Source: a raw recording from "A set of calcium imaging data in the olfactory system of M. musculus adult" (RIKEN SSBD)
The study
The authors use in vivo two-photon GCaMP imaging of sensory neurons, their axon terminals in olfactory bulb glomeruli, and mitral/tufted cells, comparing activity during nasal airflow (natural breathing, artificial sniffing or continuous flow) and during odors at several dilutions.

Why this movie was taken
It is one recording of a series pairing continuous with periodic airflow for the same odor. Here it is benzaldehyde 1:10000 under continuous airflow; the odor itself may be pulsed. Cell type (mitral/tufted dendrites in glomeruli), odor, dilution and airflow are inferred from file labels or context; the GCaMP variant is not recorded. Both panels show the same 509 x 24 µm strip (0.66 µm per pixel). Top, gray: fluorescence, fixed contrast. Bottom: dF/F against the mean of 41-46 s, blurred: black no change, red +30%, yellow +80%, white +150% or more, blue -25%, cyan -50%. 188 frames, 0.106 s apart, each the mean of 3 scans, cover 41.0-60.8 s of a 315 s recording. Stimulus times are not recorded; the first of six odor presentations is inferred at about 48 s from other trials' signals. No motion or bleaching correction, so drift can mimic dF/F changes.

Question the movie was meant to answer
Does calcium fluorescence in the strip change around the inferred odor time under continuous airflow, and if so where, when and in which direction?

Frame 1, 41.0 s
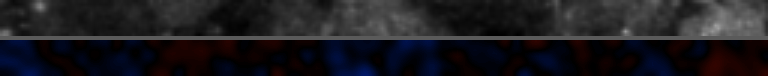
Mitral and tufted cells, the output neurons of the olfactory bulb, send apical dendrites into glomeruli, where they receive glutamate from sensory axons that all express the same odorant receptor. Several brighter neuropil patches, one mid-strip roughly 75 µm wide and the brightest at one end, are probably GCaMP-filled dendritic tufts of separate glomeruli. The dark gaps between them would be interglomerular tissue or sparsely labelled neuropil, and the small bright spots could be dendrite cross-sections or somata.

In other work, sensory input depolarizes these tufts and calcium enters through voltage-gated channels and NMDA receptors, while periglomerular and short-axon cells inhibit them. An odor can therefore raise calcium in some glomeruli and lower it in others. Sniffing normally chops this drive into bursts, partly because airflow itself can stimulate sensory neurons. Continuous flow should weaken that rhythm, letting the experiment ask how dilute benzaldehyde acts without it.

The tufts now appear to be at rest, about 7 s before the inferred odor. dF/F is faint and mixed: slightly low in the mid-strip glomerulus, slightly high in the brightest one. This frame lies within the baseline window, so these small deviations probably reflect spontaneous activity, noise or slight motion, and no response can be read from them.

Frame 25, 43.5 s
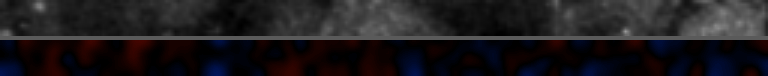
The tufts stay at rest, with no sustained calcium change about 4.5 s before the inferred odor. Their clearest deviation is brief and shared: near 41.5-41.6 s the mid-strip and brightest glomeruli both rise by about 10%, while the other tufts stay flat. Spontaneous or airflow-driven input reaching both could do this, as could a slight tissue movement.

The brightest glomerulus fluctuates most: it rises again near 42.3 s, falls about 12% below baseline by 42.7 s, is up at 42.9 s and is close to baseline now. The mid-strip glomerulus does not follow these later swings, so the two are not locked together. A swing from high to low within about 0.4 s does not exclude calcium: GCaMP6f, for example, decays in about 150 ms in cortical neurons (PMC7378796), although the variant here is not recorded. The tuft's fine bright texture fades along with the signal, as it would if a few active dendrites dimmed or if focus shifted slightly. An odor response will have to outlast or exceed these swings.

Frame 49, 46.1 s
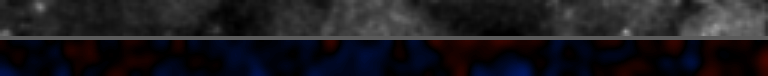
The tufts are still at rest about 2 s before the inferred odor, with no calcium change that lasts. The brightest glomerulus keeps swinging: it is about 10% above baseline at 43.8-44.0 s, about 12% below it by 44.4 s, up again at 45.2 s, down at 45.7 s and near baseline now. The mid-strip glomerulus joins the 43.8 s rise, dips faintly at 44.5-44.7 s, rises briefly at 45.7 s as the brightest one falls, and is slightly low again just before this frame.

The repeated rises suggest intermittent spontaneous or airflow-driven input to the brightest glomerulus, since sensory neurons respond to mechanical flow and continuous flow may not silence them. They keep no clear rhythm, which fits the absence of imposed sniffs. Their speed is within reach of a fast GCaMP, but they centre on the same part of the tuft, so small focus shifts from breathing or pulse remain an alternative. The bright spots hold their places, which argues against a large sideways shift but not against a change in depth.

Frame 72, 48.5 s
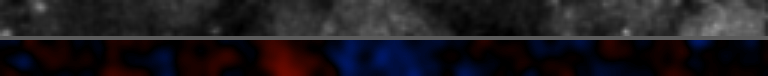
A possible first odor signal appears only now, about 0.5 s after the inferred onset: the dim neuropil bordering the mid-strip glomerulus, on the side away from the brightest one, rises by about 5% overall and 10-15% at its strongest, having been near baseline at 48.1 s. Benzaldehyde-driven glutamate release onto mitral and tufted dendrites there could cause it, but the rise must persist to count.

The mid-strip glomerulus dips by up to about 10% at 46.9-47.4 s, returns to baseline, rises slightly at 48.1 s and is low again now. Local interneurons recruited by its neighbour could be inhibiting it, but the earlier dips began before the inferred odor, so ongoing fluctuation or motion explains this as easily.

The brightest glomerulus makes its largest swing yet at 46.9 s, almost 20% overall and about 30% at its core, then falls slightly below baseline by 47.4 s. Its bright texture sharpens and fades with the swing, as either a focus shift or calcium entry into a few bright dendrites would make it do. It now sits near baseline, with no sustained odor response.

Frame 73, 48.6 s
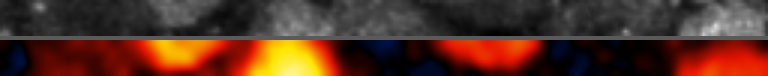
Several glomeruli now switch on almost together, about 0.6 s after the inferred odor time, probably as benzaldehyde-activated sensory axons release glutamate onto mitral and tufted dendrites and calcium enters the tufts. The neuropil that began rising at 48.5 s leads, reaching roughly 80-100% above baseline. A patch farther from the mid-strip glomerulus rises about 60-70%, one on the opposite side about 40-50%, and the brightest glomerulus about 40%.

The leading patch, which I called bordering neuropil, is probably a separate glomerulus about 60 µm wide that was dim at rest: it brightens as a rounded unit in the raw fluorescence too. The mid-strip glomerulus only returns from slightly low to near baseline, so neighbours differ, as expected if their receptors differ in benzaldehyde sensitivity.

Such a jump within 0.1 s suggests a synchronous input volley. A depth shift could also act abruptly, but the bright spots hold their places and the quiet mid-strip glomerulus makes it less likely; persistence will test this.

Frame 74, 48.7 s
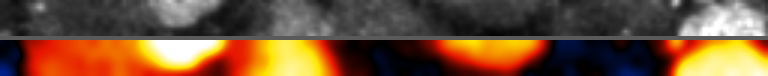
The odor-timed response is spreading and growing, with each glomerulus following its own course, probably because its receptor sets how strongly and how soon benzaldehyde drives its mitral and tufted tufts. The glomerulus that led has levelled off near 80-100%, while the rounded one beyond it overtakes it, climbing from about 60-70% to 150% or more. The brightest glomerulus jumps from about 40% to about 100%, well beyond its earlier swings, and the one between it and the mid-strip glomerulus reaches about 60-70%.

The leader's plateau could mean that its sensory input has peaked or that periglomerular inhibition already curbs it; the movie cannot separate these. Dim neuropil toward the strip's far end rises from roughly 15% to 40-50%, perhaps another weakly labelled glomerulus or out-of-focus light from active dendrites.

The mid-strip glomerulus still stays near baseline. This selectivity, with bright spots in place, strengthens the case for calcium entry over motion, though lasting persistence remains untested.

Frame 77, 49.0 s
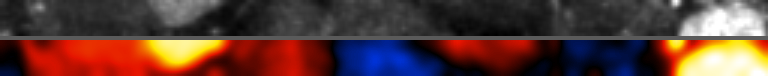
The response now splits by glomerulus: some tufts are already losing calcium, two stay strongly active, and the mid-strip glomerulus falls below rest. The glomerulus that led drops from about 80-100% to 20-30%, and the one between mid-strip and brightest declines from 60-70% to about the same. The far-end neuropil peaks near 60% at 48.8 s before it falls too. The rounded glomerulus holds near 150% until 48.9 s, then eases to roughly 100%, while the brightest climbs to at least 150% and is still about 130%. A small spot bordering the brightest one flares with it, to about 80-100%. Early input decline or feedback inhibition could make the leader's tufts transient.

The mid-strip glomerulus slides to about -15%, or -20% at its deepest, as its neighbours decay. In other work, suppression of some mitral/tufted glomeruli grows with the excitation of others (PMC11908152). Short-axon and periglomerular cells driven by active glomeruli probably inhibit its tufts here, a slower step than direct excitation. The leader's fall is within reach of a fast GCaMP, and the non-responding neuropil nearly keeps its brightness, so a focus shift across the strip is unlikely. The suppression still needs to last.

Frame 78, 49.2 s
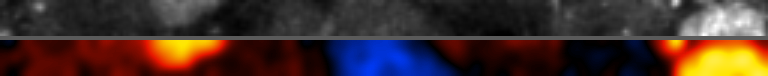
The active tufts keep losing calcium, but not in step, while the mid-strip glomerulus stays suppressed. The glomerulus that led and the one between mid-strip and brightest fall from 20-30% to about 10%. The rounded glomerulus eases from about 100% to 70-75%, and the brightest from about 130% to 85-90%. Sensory drive is probably weakening, or feedback inhibition is curbing it, with the strongest responders holding on longest. Whether the odor is still present is unknown.

The far-end neuropil drops from 30-40% to about 10%, proportionally much more than the neighbouring rounded glomerulus. Light spilling from that neighbour therefore explains it poorly; weakly labelled tufts of its own are likelier.

The mid-strip dip reaches about -17% overall and fills the glomerulus more evenly, whereas a faint dip beside the brightest glomerulus nearly vanishes. This fits glomerulus-specific inhibition. The dimming elsewhere is confined to tissue that had responded, so a focus shift across the strip explains it poorly.

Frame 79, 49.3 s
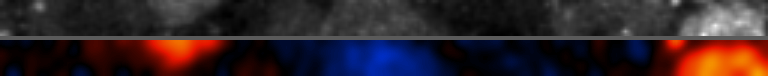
The first odor-timed calcium rise is ending in most tufts, while suppression persists in the mid-strip glomerulus. The brightest glomerulus falls from 85-90% to about 50-55% and the rounded one from 70-75% to about 45%. The glomerulus that led, the one between mid-strip and brightest, and the far-end neuropil all reach roughly baseline, with small patches just below it. Calcium is probably being cleared by pumps and exchangers as sensory drive weakens, and the largest responses simply take longest to return.

The mid-strip tufts stay near -15 to -20% without deepening, although their neighbours keep dimming. A uniform loss of focus should have lowered them too, so this modestly favours falling calcium elsewhere, and a dip outlasting much of the excitation fits continued local inhibition. A weak sub-baseline signal also reaches the edge of the glomerulus that led, perhaps the same inhibition spreading, but it is too faint to separate from noise.

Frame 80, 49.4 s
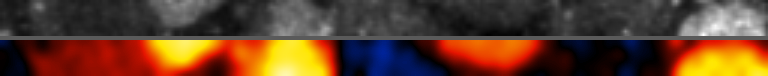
A second synchronous volley now reaches the tufts, so the preceding fall was a trough between bursts. The glomerulus that led jumps within 0.1 s from baseline to slightly over 100% at its core, at least matching its first peak, and brightens again as a unit in the raw fluorescence. The two volleys begin about 0.75 s apart. The rounded glomerulus climbs from about 45% to 90-100%, the brightest from 50-55% to 85-90%, and the one between it and mid-strip from baseline to 45-50%. Far-end neuropil returns to about 20%.

A renewed burst of sensory glutamate release probably drives this, perhaps through residual breathing, pulsed odor or circuit rhythm. Breathing-locked motion could repeat too, but the leading glomerulus showed no such flashes before the odor.

The mid-strip glomerulus remains selectively low, near -10%, but its dip narrows on both flanks, perhaps through light from active neighbours or weaker inhibition.

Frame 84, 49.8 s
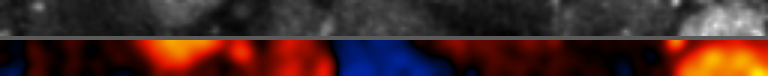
The second volley peaks and then drains within about 0.4 s, in the same order as the first: weaker tufts lose calcium early and the strongest hold it longest. By 49.5 s the rounded and brightest glomeruli reach at least 150%, the one that led about 110-120%, the one between mid-strip and brightest about 80%, and the far-end neuropil about 50%. The leader is already lower at 49.6 s while the two strongest hold, and all then fall; the strongest are now near 60%, the leader about 25-30%, and the far-end neuropil at baseline. A repeated pattern suggests that glomerulus-specific drive and inhibition set each time course, though repeated focus movement could still add to the swings.

Two roughly 10-15 µm spots, one beside the leader and one bordering the brightest glomerulus, now stand out above their surroundings. They are probably tufted or periglomerular cell bodies, where calcium clears more slowly.

The mid-strip glomerulus eases to about -7% during the volley and is back near -10%, or -15% at its deepest, with its dip widening again as its neighbours dim. That favours light from active neighbours as the cause of the earlier narrowing.

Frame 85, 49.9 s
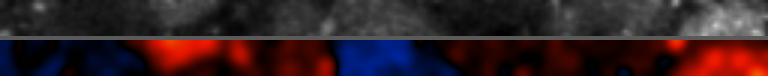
The second volley keeps draining, and the strongest tufts now hold less calcium than in the trough before it. The rounded and brightest glomeruli drop from about 60% to 25-35%, below their level at 49.3 s, while the one that led falls from 25-30% to about 10%. Sensory drive has probably paused, leaving pumps and exchangers to clear calcium. Losing around half the signal in 0.1 s needs a fast indicator: GCaMP6f, for example, decays in about 150 ms in cortical neurons (PMC7378796), so calcium removal can plausibly account for most of it.

The small spots beside the leader and bordering the brightest glomerulus fade less than nearby neuropil, supporting slower calcium clearance in cell bodies.

Far-end neuropil now slips a few percent below baseline over a broad area. Inhibition spreading after excitation could do this, but that tissue is dim, so a slight focus change would look similar. The mid-strip glomerulus remains near -10% without deepening as its neighbours dim, so its suppression still looks locally controlled.

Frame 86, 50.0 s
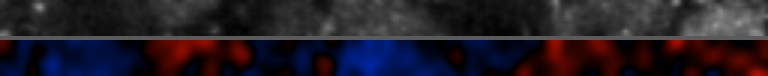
The active tufts return most of the way to rest, probably because sensory drive has stopped and calcium is being removed. The brightest glomerulus drops to about 5-10% and the rounded one to 10-15%. The rounded one has fallen by a similar fraction in each step since its peak, as a decaying indicator would, and the last falls are steep for the brightest. Inhibition pulling calcium toward a level below rest could steepen them. A focus jolt is not needed, because the bright spots and the tissue that never responded keep their places and texture.

Neuropil just beyond the glomerulus between mid-strip and brightest, which took no part in either volley, rises patchily by about 10-15% near a fine bright process. Weak late activity or a sideways shift of under 1 µm could produce this, so it says little.

The glomerulus that led is at baseline, while the small spot beside it stays weakly positive. Far-end neuropil is about 5% low and the mid-strip glomerulus near -10%, while faint lows appear between the mid-strip glomerulus and its neighbour. Inhibition after the volley could spread this way, but only the long-standing mid-strip dip is convincing as suppression.

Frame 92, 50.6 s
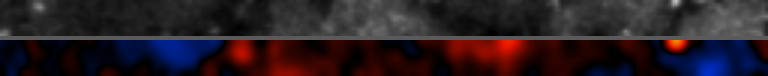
Activity turns over: the two strongest responders sink below rest, the mid-strip glomerulus escapes suppression, and a slower second phase begins. The brightest glomerulus passes below baseline by 50.1 s and stays about 5-10% low, nearly 20% in part of its tuft; the rounded one is about 12% low by 50.4 s. Periglomerular inhibition or after-hyperpolarization following strong firing could do this. Both also undershoot after their volleys in the paired periodic-airflow recording, which favours biology over a chance focus jolt, although slow drift remains possible.

The mid-strip dip fills in from about 50.3 s and is now at or slightly above baseline, as expected if its inhibition faded once its neighbours went quiet.

No third volley comes at the spacing of the first two. The leader dips to about -10% near 50.2-50.3 s and is only now turning positive. The glomerulus between mid-strip and brightest rises before it, weakly from 50.2 s and to about 20% now, and both small spots grow from about 50.4 s. In other work some juxtaglomerular cells respond to odor offset (PMC3578271). Offset firing or renewed drive could explain this phase, but when the odor ended is unknown.

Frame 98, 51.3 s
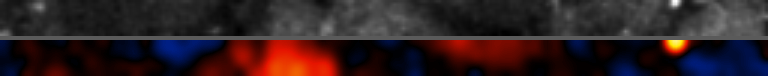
The glomerulus that led now joins the slow second phase and becomes its largest neuropil signal. Its tufts climb from about 10% to nearly 30% above baseline over 0.7 s, or 40-45% at their strongest, and the glomerulus also brightens in the raw fluorescence. It is not alone: the glomerulus between mid-strip and brightest holds about 15%, and the spot beside the leader reaches about 35% at 50.7 s. Unlike the abrupt shared volleys, this gradual rise suggests less synchronous sensory input, an odor-offset response or release from inhibition, though whether odor is still present is unknown.

The rounded and brightest glomeruli stay about 10% below rest. The brightest is lowest near 51.0-51.1 s, about -20% in places, and the rounded one's low shrinks slightly. Such opposing responses fit glomerulus-specific drive and inhibition better than a uniform focus shift, but uneven depth drift remains possible. The mid-strip glomerulus dips only faintly around 51.1 s, then returns near baseline, so strong suppression has not resumed.

The spot bordering the brightest glomerulus rises to about 90% at its centre by 50.9 s and holds there while the adjacent tufts stay low. An inhibitory juxtaglomerular cell could behave this way, but its identity and output are unseen.

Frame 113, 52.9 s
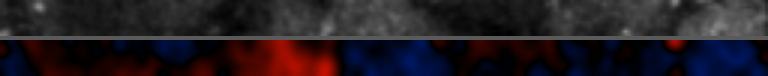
The slow second phase of activity is now subsiding. The glomerulus that led holds about 25-30% above baseline, nearly 50% at its strongest, until roughly 52.0-52.2 s, then eases to about 15-20%, without a new shared volley. Its signal concentrates along an oblique band, matching a faint process in the raw fluorescence, so a few dendrites probably carry much of it. The gradual decline fits fading drive and calcium clearance better than an abrupt focus jolt.

The spot bordering the brightest glomerulus falls from about 90% to about 20% at its centre, and the glomerulus between mid-strip and brightest fades almost to baseline. The adjacent tufts are low again as the spot fades, so these frames give little support to the idea that this cell inhibits them.

The brightest glomerulus stays below rest until 51.9 s, rises slightly above it at 52.0 s as its texture sharpens, and is about 8% low again by 52.5 s. Its first low therefore lasted about 1.8 s, whereas none of its pre-odor lows lasted 0.5 s. That fits a genuine undershoot with fluctuation on top, although drift since the baseline could contribute. The mid-strip glomerulus alternates around baseline.

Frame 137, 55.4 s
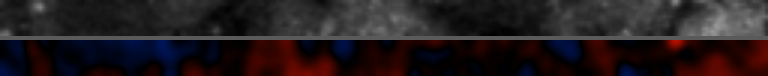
The odor-timed activity has shrunk to a low residue in the glomerulus that led, while the other tufts fluctuate at or somewhat below rest. The leader settles at about 5-10% above baseline, 10-20% at its strongest, without a new shared volley. This persistence probably reflects weak continuing input or slow calcium clearance, though slight drift could also hold it above baseline.

The brightest glomerulus spends most of this time low. It falls to about -15% at 54.1-54.2 s, touches baseline near 54.5 s, falls as deeply at 55.0 s and is now slightly positive. Its fine texture fades with each low, as it would with falling calcium or a focus shift. A lingering undershoot with fluctuation on top would look like this, and so would slow drift; these frames cannot separate them.

The mid-strip glomerulus rises about 15% at 53.3 s, then sits about 5-10% low from 54.1 to 54.9 s with no neighbouring volley. This dip is shallower and shorter than the one at 49.0-50.3 s. It need not follow the brightest glomerulus, so spontaneous activity or uneven tissue movement remains possible.

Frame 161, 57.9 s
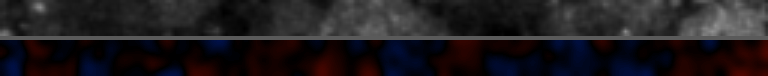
The last odor-timed residue is now nearly gone. The glomerulus that led stays about 5-10% above baseline, 10-18% at its strongest, until roughly 57.4 s, even while the mid-strip glomerulus beside it alternates, then fades to a few percent. Weak drive ending as its dendrites clear calcium could explain this, although a signal this small cannot exclude drift. The rounded glomerulus stays near rest, and no new shared volley appears.

The mid-strip glomerulus is about 5-10% low from 55.8 to 56.5 s, rises to about 7% at 56.7 s, then goes low and slightly high again before ending mixed. The brightest stays below rest from 55.6 to 57.7 s, deepest at about -15%, and then returns to baseline. They share some lows but oppose at 57.5 s, so uneven focus shifts, spontaneous activity or both may contribute.

These unprompted mid-strip dips reach only about half the depth of the one near 49 s and last about half as long. That earlier episode therefore still stands apart in depth, duration and timing, which favours inhibition.

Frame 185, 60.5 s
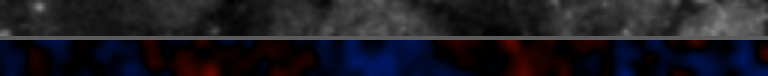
The tufts remain near rest with no new shared volley, but a weak residue in the glomerulus that led has not quite ended. It fluctuates between about 0 and 10%, with its strongest part reaching about 17% at 58.5 s, and is now at the low end. Weak residual input or spontaneous firing of its mitral and tufted cells could do this, as could drift since the baseline.

The mid-strip glomerulus makes only brief single dips of about 5-7%, near 58.8, 59.6 and 60.5 s, and returns to about baseline between them. None approaches the depth or the 1.3 s duration of the low near 49-50 s, so ordinary fluctuation does not reproduce that episode.

The brightest glomerulus falls to about -12% at 59.0 s as its texture fades, recovers by 59.3 s and dips again at 60.2 s. Active dendrites dimming or a small focus shift could each do this. The early shared, glomerulus-specific rises remain the clearest odor-timed response, with the mid-strip low at the same time the best candidate for suppression.

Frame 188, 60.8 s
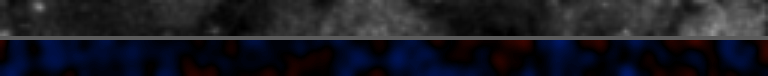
The tufts end this stretch at rest, fluctuating without any odor-like volley. The mid-strip glomerulus goes from about -6% at 60.5 s to slightly positive at 60.6-60.7 s, at most 10% in places, and is just below baseline now. Changes this small could be noise, slight movement or weak spontaneous activity, and its neighbours do not follow.

The glomerulus that led is back at baseline, so its residue can no longer be told from flicker. The brightest dips faintly at 60.7 s and ends mixed, and the far-end neuropil stays slightly low.

The movie therefore supports brief, glomerulus-specific excitation in two shared volleys after the inferred odor time, then a slower second phase in the leader, a neighbouring glomerulus and two small spots. It also supports a decrease: the mid-strip glomerulus was low throughout both volleys' decay, more deeply and for longer than at any other time. The same glomerulus dips at the same time in the paired periodic-airflow recording, so odor-locked suppression is likely, although the interneurons that would cause it are not seen.

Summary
Mitral and tufted cells receive glutamate from sensory axons in glomeruli, each tied to one odorant receptor. Excitation admits calcium into their tufts, and local interneurons shape the response. From 41 to 48 s the tufts were near rest, apart from brief swings of about 10-20%, largest in the brightest glomerulus, which may be spontaneous or airflow-driven calcium or small focus shifts. A dim glomerulus beside the mid-strip one began rising at 48.5 s. By 48.6-48.9 s several glomeruli had joined, and the rounded and brightest ones reached about 150% or more above baseline. Calcium then fell, and a second shared volley began at 49.4 s, peaked near 49.5 s and had largely drained by 50.0 s. The mid-strip glomerulus instead sat about 10% below baseline from 49.0 to about 50.3 s, deepest at -17% near 49.2 s. Afterwards the rounded and brightest glomeruli undershot, while a slower second phase began in the glomerulus between mid-strip and brightest, two small spots and then the leader, which reached 25-30% (nearly 50% at its strongest) around 51.3-52.2 s. By 60.8 s all were fluctuating near rest. Glomerulus-specific sensory drive with local inhibition probably explains these differences.

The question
The movie answers much of it. Fluorescence clearly rises near the inferred odor time: frames from 48.6 to 49.0 s and 49.4 to 49.8 s show two shared volleys in separate glomeruli, far above every earlier swing, while the mid-strip glomerulus does not join. The 51.3 s frame shows the slower second phase. A decrease is also likely. The mid-strip dip at 49.0-50.3 s is the deepest and longest of the stretch; later dips reach only about half its depth. In the paired periodic-airflow recording the same glomerulus dips to about -16% at 48.5-49.6 s, and the rounded and brightest glomeruli undershoot there too. That recording also shows a 0.6 s rhythm before the odor in several tufts, which has no clear counterpart under continuous flow. Because odor onset was inferred from signals and each condition is one short stretch, true latency and odor causation cannot be established.

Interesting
1. Two volleys start about 0.75 s apart despite continuous airflow; under periodic airflow they come about 0.65 s apart, close to the 0.6 s sniff. Residual breathing, pulsed odor or circuit rhythm could pace them here. I am confident of the repetition, not its cause. Recording respiration and odor concentration, and testing steady odor, would separate these.

2. The mid-strip glomerulus is suppressed while its neighbours are excited. In other work, suppression of some mitral/tufted glomeruli grows with excitation of others (PMC11908152). I am fairly confident of the dip, less so of inhibition as its cause. Silencing short-axon or periglomerular cells while imaging sensory axons and dendrites together would test it.

3. A small spot bordering the brightest glomerulus joins the first volley, reaching about 100%, and then rises again to about 90% near 50.9-51.4 s while the adjacent tufts are below rest. Some juxtaglomerular cells fire at odor offset (PMC3578271), so this may be one, or a tufted cell. The signal is clear, also in raw fluorescence, but its identity is a guess, and the paired recording shows no comparable late rise. Cell-type labelling, a recorded odor end and targeted silencing could test its identity and any influence on the tufts.

